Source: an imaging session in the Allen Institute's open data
# Somatostatin cells in a mouse that ran instead of working

This mouse was meant to spend an hour licking for water whenever a picture changed. The spout registered one lick in the whole session. Instead the animal sprinted and stopped, 320 times, typically running for 6.7 seconds at about 40 cm/s and pausing for 3.2. All the while the same familiar pictures kept flashing, and a microscope watched 13 inhibitory neurons in its primary visual cortex.

The failed task became a natural experiment on how movement affects inhibitory cells, almost free of licking and reward. Running did little to these cells by itself, but it multiplied their response to pictures by 2.6. The amplification overshot at the start of a run, when the eyes usually jumped too, and was gone as soon as the wheel stopped. Then a short film showed that even the amplified responses used only a small part of the cells' range.

## The cells and the experiment

Somatostatin (SST) cells are a major class of cortical inhibitory neuron. From other work, they gather excitation from many surrounding pyramidal cells and return inhibition mainly to those cells' dendrites. They prefer large, high-contrast stimuli and are thought to help a scene's surroundings suppress the response to its centre (Dipoppa et al., 2018; Millman et al., 2020). They inhibit, and are inhibited by, a second class, the VIP cells, which become active during running. An influential model therefore held that running silences SST cells. Later studies found the opposite when there is something to see (Pakan et al., 2016; Dipoppa et al., 2018).

The cells here lay in one plane 290 µm deep, probably near the bottom of layer 2/3, in a male mouse nearly six months old. They carried the calcium indicator GCaMP6f, so activity appears as a percentage rise in brightness, an indirect and nonlinear measure of firing. The faint glow of surrounding fibres, called neuropil, can contaminate that signal and is considered where it matters.

The head-fixed mouse saw eight natural pictures, familiar from 27 earlier sessions. One picture flashed for a quarter of a second every three quarters of a second until another replaced it. There were 4,604 flashes, 350 changes and 193 flashes deliberately left out. Five minutes of grey screen came before and after, and then ten repeats of a 30-second film.

No lick followed any of the 345 changes that could have earned water, or the five free drops at the start. A faulty lick sensor cannot be excluded. In the first half hour the running mouse still slowed by an extra 6 cm/s after a change, but this sign of interest was absent in the second.

## Running amplifies vision and adds little alone

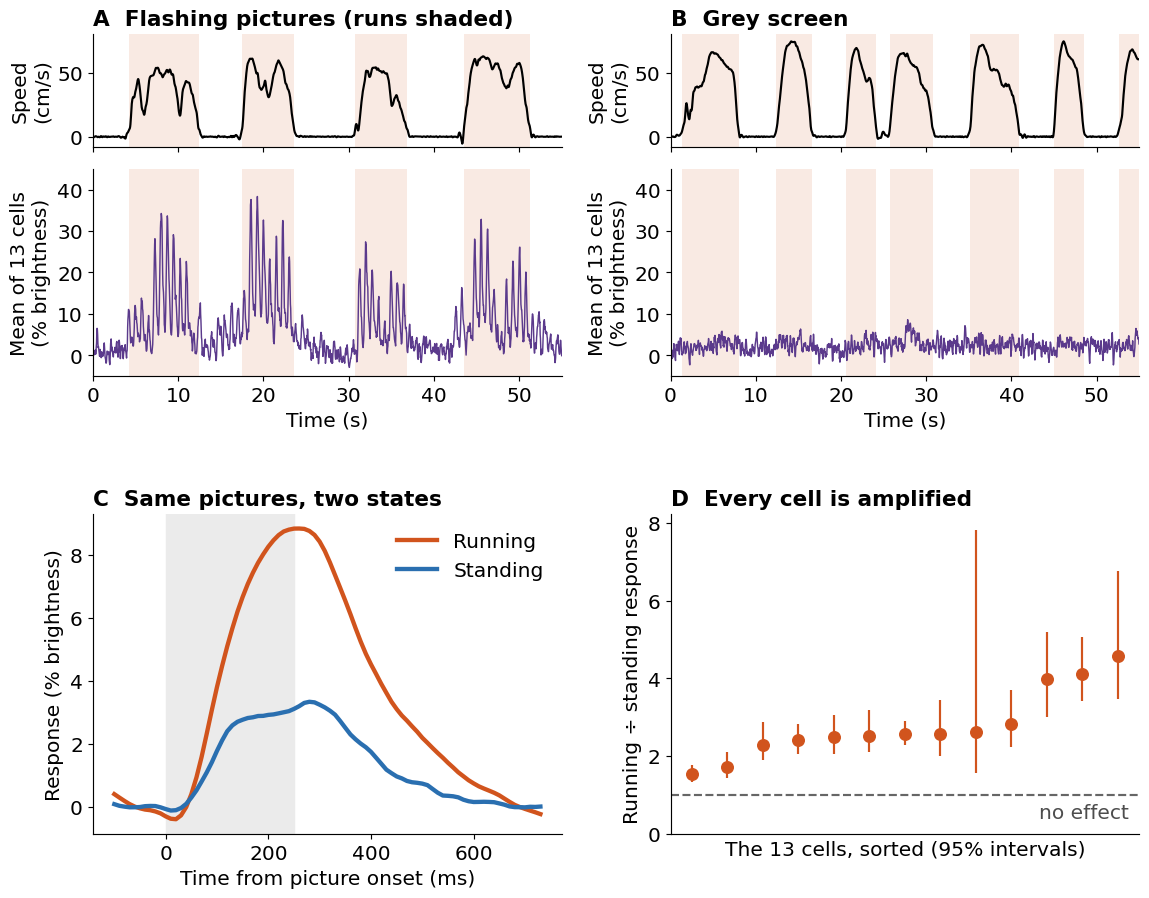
During running, a flash brightened the average cell by 7.3%. During standing, the same pictures gave 2.8%. The ratio, or gain, was 2.6, with a 95% interval of 2.4 to 2.9. All 13 cells were amplified, by factors from 1.5 to 4.6. Most of the effect came from running at all: the gain was already 2.1 at 10 to 25 cm/s and reached 3.1 above 55 cm/s.

On the grey screen after the pictures, the mouse sprinted even faster and the cells stayed nearly quiet. Running raised their mean brightness by 1.0%, or by 0.1% with all the neuropil signal subtracted. The corresponding rises during pictures were 3.8% and 2.7%. Single cells shifted a few percent up or down on grey, which small changes in focus could explain. This is a weaker effect than the rise on a grey screen that Dipoppa and colleagues found in most SST cells, though sparse firing could have gone undetected here.

Simple artefacts do not explain the gain. It was 3.0 after full neuropil subtraction, and between 2.3 and 3.0 in each third of the hour. The brain slid about 4 µm during runs and the eyes moved, but the gain was 3.0 at matched sideways brain position, 2.7 at matched gaze and 2.6 when the eye had been steady for two seconds.

The probable mechanism is that running strengthens the visual excitation reaching SST cells, as in the circuit model of Dipoppa and colleagues. With no picture there is little to strengthen. Whatever extra inhibition VIP cells delivered during these runs, excitation outweighed it.

## The gain overshoots, then ends with the run

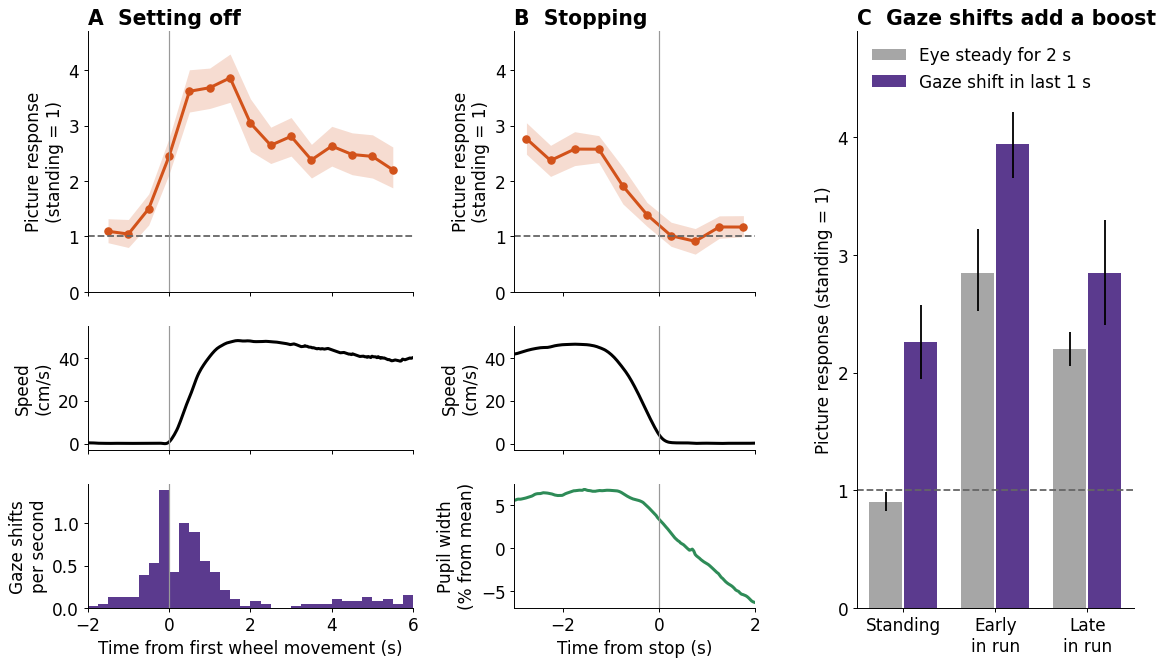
Across 152 starts from rest, a flash that coincided with the first movement of the wheel already drew more than twice the standing response. Over the next second and a half the gain reached about 3.8. By three seconds it had settled near 2.5, although the mouse was still running fast. At equal speeds, flashes in the first two seconds of a run drew responses about 50% larger than flashes more than four seconds in.

The cells gave little warning of a start. Half a second beforehand, responses were a third or more above their level earlier in the pause, but the rise was no longer reliable once eye movements and the faintest twitches of the wheel were excluded.

Across 175 stops, the gain fell as the mouse braked. In the first three quarters of a second of standing it was back at 1.0, while the pupil, the usual index of arousal, still held about two thirds of its running dilation. At matched pupil size, running still amplified responses 2.4-fold. Picture identity alone predicted 30% of the flash-to-flash variance in the group's response on held-out data. Adding the time course of the pupil raised this to 45%, and adding that of running instead raised it to 52%. Once running was known, the pupil added almost nothing.

Arousal chemistry could still be responsible, because the pupil lags it by half a second to a second. In other mice, noradrenaline fibres in cortex surge as walking starts, fade during the bout and fall quickly at its end. Acetylcholine fibres stay active throughout (Reimer et al., 2016) and signal whether the mouse runs more than how fast (Yogesh and Keller, 2024). One guess is that acetylcholine supplies the plateau and noradrenaline some of the overshoot. The abrupt ending fits less well with the slow decline of acetylcholine signals that Reimer and colleagues saw, and might reflect a more direct motor input. Neither transmitter was measured here.

## A jump of the eye also boosts the response

The overshoot does not belong to running alone. The mouse abruptly shifted its gaze around 80% of starts, against 8% of equally long stretches in mid-run. Even in the standing mouse, the 81 flashes that came within a second of a gaze shift drew 2.5 times the response seen with a steady eye, or twice the response at matched eye position. Late in a run the boost was 1.3-fold. When the eye stayed steady, the overshoot shrank from about 50% to about 30%.

The boost depended on how long the picture had been repeating. During running, a recent gaze shift enlarged the response to a long-repeated picture by about 60%, but made no reliable difference on the first two flashes of a new one. The overshoot was likewise 70% for long-repeated pictures and 19% for new ones.

This suggests release from adaptation. A jump of the eye puts the old picture on a fresh part of the retina, so to this patch of cortex it may look much like a new picture. Eye movements are also known to send a non-visual signal to visual cortex through the thalamus (Miura and Scanziani, 2022), which could contribute.

## SST activity depends on which picture is shown

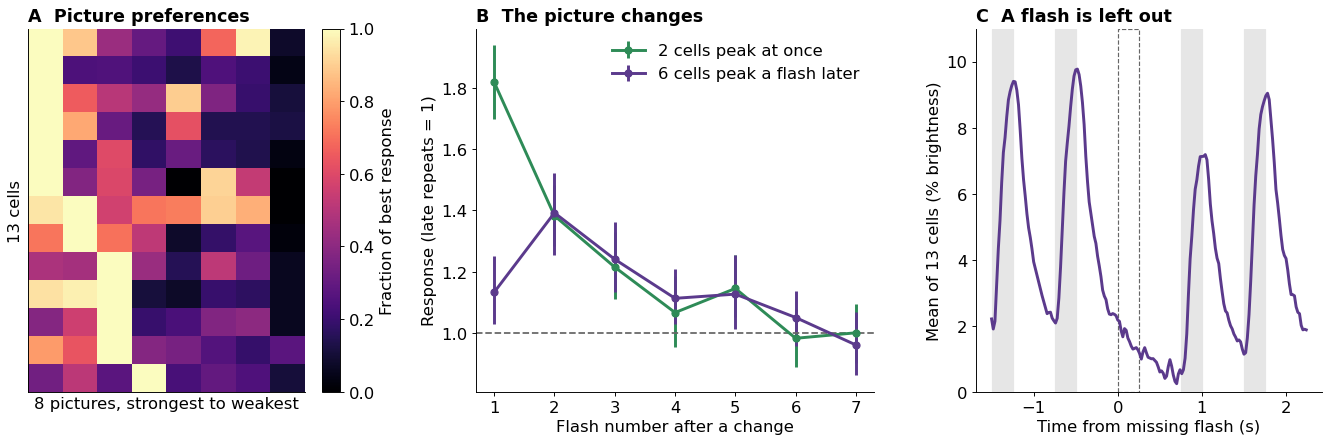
The cells began to respond about 60 ms after a picture appeared and peaked at 270 ms. They agreed broadly on which pictures mattered. The most effective picture raised their mean brightness by 11%, the least effective by 1.2%, and that weak picture ranked last for 11 of the 13 cells. Twelve cells had their favourite among the same three pictures, or nine with full neuropil subtraction. Timing depended on the picture too: the group reached half its peak in 70 ms for the fastest and 150 ms for the slowest.

Within that consensus each cell had its own profile. The typical cell gave more than half its best response to three of the eight pictures, and its profile was nearly identical in the two half hours (median correlation 0.97). Together the 13 cells identified the picture on 66% of single held-out flashes during running and 40% during standing, against 12.5% by chance.

Running roughly preserved the profiles (median correlation 0.79), but it was not a perfect volume control. Only five cells kept the same top picture, and one picture was amplified just 1.2-fold, against 2.2 to 3.5 for the others. That exception rose to 2.5 when the eye was near its usual position, so gaze probably accounts for some of the reshuffling.

The shared ranking probably reflects how much contrast each picture placed in the part of the visual field served by this patch of cortex. The individual profiles suggest that each cell samples its own set of excitatory neighbours. The pictures were not available to test either idea.

## A change reaches some cells at once and others a flash later

Although no lick marked the changes, the SST cells registered them. Compared with late repeats of the same picture in the same running state, the first flash after a change drew a 32% larger response. The second was 38% larger, the third 26% and the fourth 12%. The excess had largely gone by the sixth, about four seconds after the change.

This average hides a spectrum. At one end, two cells responded most to the first flash, with an excess of 82% that fell to 38% on the second. At the other, six cells showed only a 13% excess at first and climbed to 39% on the second. The other five were intermediate or too weak to call. The cells' ordering from early to late was reproducible between alternate minutes of the session (rank correlation 0.81), though less so between half hours (about 0.5). The difference survived both neuropil subtraction and an allowance for calcium lingering from the previous flash.

The early cells probably inherit a burst from excitatory cells that have not yet adapted to the new picture. The late cells may be briefly held back, perhaps by VIP cells, or may need repeated input to build up their response. SST cells are known to divide into those that weaken and those that strengthen during sustained stimulation (Heintz et al., 2022). The two early cells also had the two smallest running gains, but two cells cannot define a subtype, and across all 13 running gain and change response were not reliably related.

A missing flash excited none of the cells. Their signal simply kept decaying, and the next flash brought no rebound. Its response started from a lower level and so peaked lower, but the rise was of normal size, or about 15% smaller once lingering calcium is allowed for. VIP cells in this task are known to ramp up through such gaps (Garrett et al., 2020), so they could be restraining SST cells when the picture returns.

## A film reveals how much range was unused

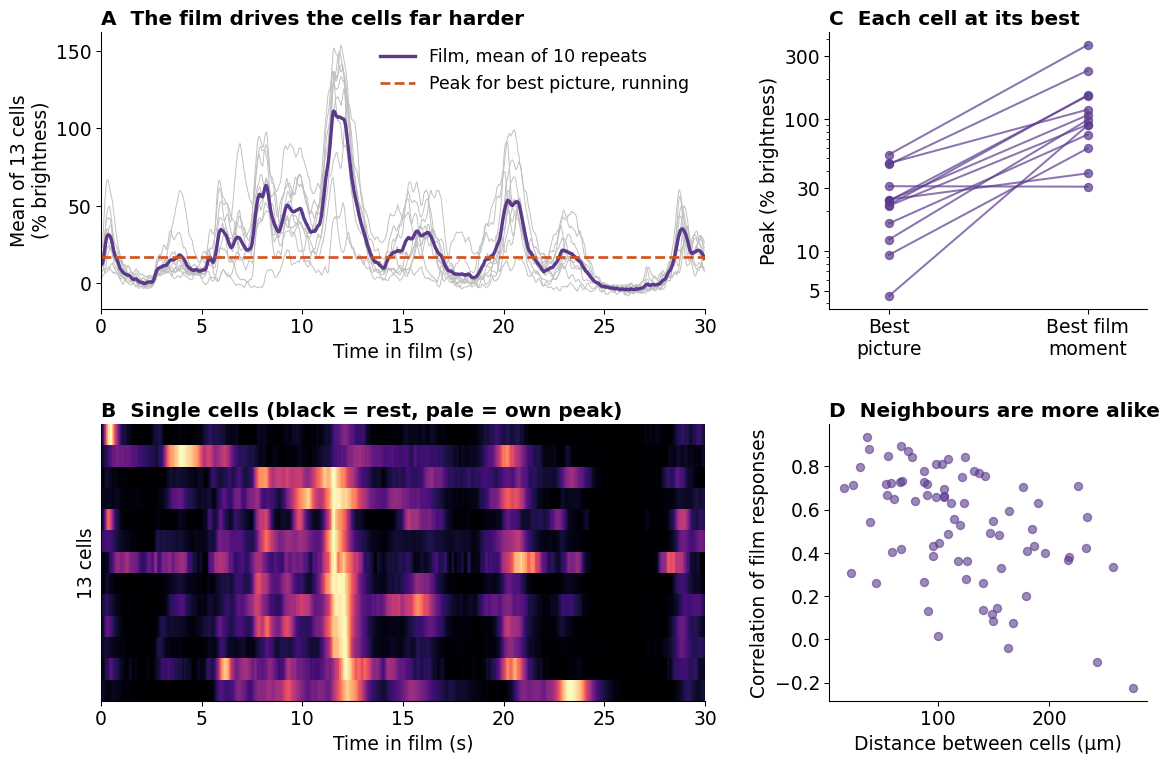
Measured from the grey-screen level, the cells averaged 2.9% during the hour of pictures and 23% during the film, nearly eight times more, although pictures filled the screen only a third of the time. The typical cell peaked at 98% at its best moment in the film, against 24% for its best picture during running. Cell by cell, the median ratio was five. Film responses were highly repeatable, with a median correlation of 0.94 between the averages of odd and even showings.

Ten of the 13 cells reached their maximum in the same brief passage, 11.5 to 12.2 seconds into the film. The other three had moments of their own. The most striking was the cell that responded least to pictures, never averaging more than about 5%. It jumped to 89% about half a second into the film. Judged on the pictures alone, it would have seemed almost blind.

Running still amplified responses to the same film frames, about twofold, but it cannot explain the contrast with pictures. The cells were more active when the mouse stood watching the film (14%) than when it ran in front of pictures (4%). Nor is a slow rise in excitability enough, since picture responses during running grew by less than half over the hour and were level for its last 20 minutes.

Continuous stimulation lets calcium accumulate, and the indicator exaggerates high firing rates, so the ratio in spikes is probably smaller. Even so, the typical cell's steepest quarter-second rise in the film was more than twice its entire best picture response.

Excitatory synapses onto SST cells are known to strengthen during sustained firing, which should favour a moving scene over brief stills. That is a plausible mechanism. But the film was also less familiar than the pictures, and the pupil was wider during it. This session cannot separate motion, duration, novelty and arousal.

## The cells share one common fluctuation

Responses to an identical picture varied from flash to flash, and the cells tended to vary together, with a mean pairwise correlation of 0.22. Accounting for running, pupil, gaze, brain movement, recent changes and slow drift left 0.14. Full neuropil subtraction lowered that to 0.09, still well above the value of under 0.01 for shuffled flashes.

The correlation was about 0.2 when a picture drove both cells of a pair well, 0.05 when it drove neither, and 0.03 on the grey screen. This does not show that the coupling itself changes. About 90% of the variance in a weakly driven cell was background noise, and a fixed coupling diluted by that noise predicts the whole difference between pictures.

One common fluctuation carried 23% of the unexplained variance, against about 9% by chance, and there was little sign of a second, rival group. Pairs that fluctuated together during pictures also responded alike to the film (rank correlation 0.70). The two early change-responding cells stood largely outside this chorus and were barely coupled to each other.

The pattern suggests shared excitatory input whose strength varies from moment to moment. Electrical junctions between SST cells could contribute, but correlations cannot distinguish the two.

## Neighbours may be more alike

Cells less than 100 µm apart had film responses that correlated at 0.64 on average, against 0.38 for cells more than 175 µm apart. The decline with distance was unlikely under shuffled cell positions (p = 0.01) and survived full neuropil subtraction (p = 0.03). It did lean on the two outermost cells. Without them the correlations were 0.68 and 0.60, and the decline was no longer reliable.

The other measures gave less support for local clusters. Neighbours seemed to prefer similar pictures, but that trend disappeared with full neuropil subtraction. Shared flash-to-flash fluctuations showed no reliable dependence on distance over the 16 to 275 µm sampled. The simplest reading is that nearby cells view overlapping parts of the screen, so a moving object reaches them together, while the signal that sets their gain covers the whole patch.

## What this suggests about the circuit

In this one mouse, SST activity behaved roughly as the product of two quantities: how strongly the scene drove this patch of cortex, and a gain that followed locomotion to within about a second. Responses grew whenever the view was refreshed, whether by a new picture or by a jump of the eye, and were especially large as the animal set off, when running and gaze shifts coincided. It is tempting to think that dendritic inhibition is turned up then to keep pace with stronger excitation. That remains a guess, because no excitatory cells were recorded, and 13 cells in an animal that was not performing may not represent the circuit at work on a task.

